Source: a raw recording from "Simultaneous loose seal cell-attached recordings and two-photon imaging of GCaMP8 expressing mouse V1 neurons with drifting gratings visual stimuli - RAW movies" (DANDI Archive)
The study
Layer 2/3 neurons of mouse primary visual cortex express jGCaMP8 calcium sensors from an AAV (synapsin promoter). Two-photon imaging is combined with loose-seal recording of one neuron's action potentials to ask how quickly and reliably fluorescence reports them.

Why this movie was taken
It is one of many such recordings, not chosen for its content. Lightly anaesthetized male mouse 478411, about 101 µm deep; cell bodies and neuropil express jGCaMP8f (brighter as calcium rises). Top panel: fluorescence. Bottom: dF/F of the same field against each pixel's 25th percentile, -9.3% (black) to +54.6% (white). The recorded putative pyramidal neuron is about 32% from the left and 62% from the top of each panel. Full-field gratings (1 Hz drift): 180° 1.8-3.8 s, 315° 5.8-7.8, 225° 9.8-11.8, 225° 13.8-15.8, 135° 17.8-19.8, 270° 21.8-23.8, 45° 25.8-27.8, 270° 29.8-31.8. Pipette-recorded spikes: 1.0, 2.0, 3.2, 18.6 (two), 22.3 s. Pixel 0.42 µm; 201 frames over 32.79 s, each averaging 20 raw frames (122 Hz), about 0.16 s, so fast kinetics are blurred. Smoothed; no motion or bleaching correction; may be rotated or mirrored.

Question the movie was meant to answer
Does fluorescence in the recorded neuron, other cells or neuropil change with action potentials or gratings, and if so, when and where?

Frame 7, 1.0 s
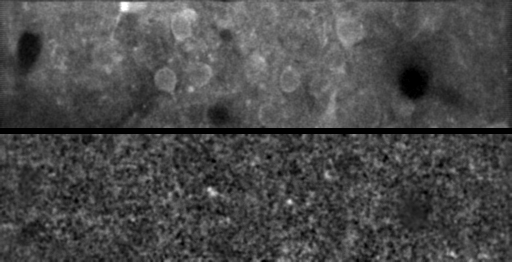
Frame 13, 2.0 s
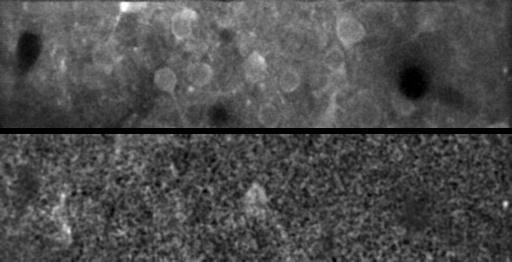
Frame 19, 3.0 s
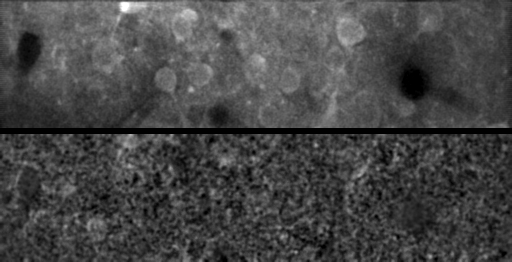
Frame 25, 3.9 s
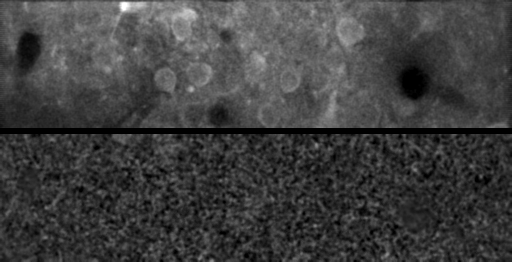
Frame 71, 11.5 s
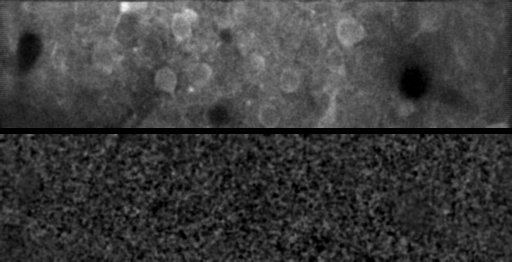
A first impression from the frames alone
Perisomatic hot spots that recur at fixed places through the movie, in spontaneous as well as visual episodes. Seen in frames: the spot by the neighbour stands out at 1.0, 6.6, 11.1, 14.9, 15.9, 17.7, 22.5, 23.3 and 30.8 s. The spot by the small ring soma stands out at 1.0, 6.6, 7.4, 14.9, 22.5, 23.3, 30.7 and 30.8 s. The two often coincide, including in the spontaneous rise at 1.0 s, but the neighbour's spot also lights at 11.1 and 15.9 s when the neuropil is nearly quiet. The adjacent somata do not fill at these times. Inference: these could be very active boutons contacting the somata (possibly inhibitory axons, which commonly target somata) or spines, and shared timing could mean one axon or one common input. The notes treated such spots as isolated flashes.

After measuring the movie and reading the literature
Scattered micron-sized spots in visual cortex flash together
In one mouse visual cortex movie, two spots two to three micrometres wide near cell bodies, and at least six others scattered over about 105 micrometres, repeatedly brighten together beyond the general background, as release sites along a nerve fibre might, but they are not especially gathered at cell bodies and the fibre itself was not traced.

What could not be tested comes first: no axon could be traced, the cell type is unlabelled, and frames averaged over 0.16 s cannot show whether spots fire within milliseconds of each other. The idea that these spots specifically target cell bodies came out negative: 1 of 12 candidate puncta is within 2 µm of a soma edge, where chance gives 15%.

The observation itself holds. The two spots are fixed structures of two to three micrometres. Spot A, near the recorded cell's neighbour, reaches 62% dF/F while nearby neuropil changes 15%; spot B, on the rim of a ring-shaped soma, reaches 51% against 12%. Resting brightness is not low, raw change is about three times neuropil, and the field hardly moves. B is weaker than the first reader described at several listed times.

A and B rise together. After neuropil is removed they correlate at 0.70 (0.57-0.78 by bootstrap), and at 0.68 after delayed, nonlinear and slow neuropil terms, against at most 0.23 for shifted controls. All 22 B peaks fall within a frame of raised A, and B is raised at 27 of 27 A peaks, or 21 of 27 by a stricter threshold. The somata beside them do not share the signal, and the recorded neuron spikes too rarely to own it.

They are not alone. Places chosen by correlation with A in the first half of the movie kept it in the second half in 7 of 10 cases, giving 8 puncta over about 105 µm; 3 failed. A stricter blind search kept only two partners, B and (397,24). My earlier count of 12 was inflated by selection.

I infer, without showing it, that A and B are boutons, more likely than not on one axon: their noise-corrected correlation is 0.85-0.96. Against one axon for all, C and D reach only 0.60-0.83 with A. Common drive to several axons, or dendritic pieces, remains possible. Responses in most grating directions and spontaneously would suit an interneuron but do not identify one.

Of five other movies, one shows the same pattern clearly (79 of 88 pairs held out), one weakly, one mixed and two cannot be read.

The source paper's passages treat cortical cell bodies and neuropil correction, not cortical boutons. Grouping V1 boutons into axons by shared calcium is established (PMC8572142), and active GABAergic boutons, some round somata, are known (PMC13096637). What remains is a modest new instance in dense, mixed labelling.

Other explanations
1. Different axons under common drive (40% for A-B; more likely than not for C and D). For: lower corrected correlations for C and D; neuropil is coherent under light anaesthesia; 0.16 s averaging merges nearby events. Against, for A-B: 0.68 after flexible neuropil removal.

2. Spines or dendritic segments (15%). For: elongated partner at (351,101), elongated (30,85) on the seed map, though its neighbour (26,89) failed held-out. Against: mostly isolated puncta tens of micrometres apart with no dendrite seen.

3. Low-baseline dF/F, bleaching or motion artefact (under 2%): baselines equal or exceed the surround, raw change is 3 times neuropil, shifts tiny.

4. Recorded neuron's axon (under 3%): 6 spikes in the clip against 27 A peaks above 15%; A does not follow those spikes consistently.

5. Soma signal leaking into the spots (under 2%): residual correlations are negative or near zero.

Rivals 1 and 2 are not exclusive of each other.

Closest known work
Nearest: PMC8572142 (opened in part). Thalamic boutons in V1, including superficial layer 2/3, are grouped into axons by correlated calcium. Same: scattered co-active boutons assigned to an axon. Differs: there only thalamic axons were studied; here all neuron types are labelled and the source is unknown. What is left as new is only that such groups can be pulled from dense synapsin-labelled neuropil in these recordings.

PMC13096637 (opened in part): GABAergic boutons in superficial V1, population coupling, baskets round excitatory somata, GCaMP6s. Same: active boutons, some perisomatic. Differs: cell type labelled, amyloid model.

PMC5519560 (opened in part): neuropil coherent to 200 µm under light anaesthesia with gratings; patches, not puncta.

PMC10963032 (opened in part): chandelier cells synchronised and weakly tuned; passages read show no bouton calcium.

PMC5792425 (opened in part): bouton size changes and somatic population coupling in L2/3.

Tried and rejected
Low baseline, motion, soma leakage and the recorded neuron's axon. Neuropil timing or saturation: r still 0.68. Perisomatic enrichment: not found, 1 of 12. My own first count of 12 co-active puncta was chosen by correlation over the whole movie, so its eigenvalue of 5.07 against 1.81 is inflated by selection; the held-out count is 8 including A. Fixed-threshold pair counts exceeded the null in all movies, but maps and held-out pairs narrow the clear repeats to 1 of 5. Control: the bright resting spot at (191,89) keeps its own time course, residual r with A -0.01.

Processing: averaging 20 raw frames (0.16 s) and smoothing blur timing and shape and can make close events look simultaneous; they would not create fixed puncta or synchronise places 33 µm apart at this level against shift controls. The single optical plane hides any connecting axon, and 32.8 s with mostly single grating repeats gives no tuning estimate.

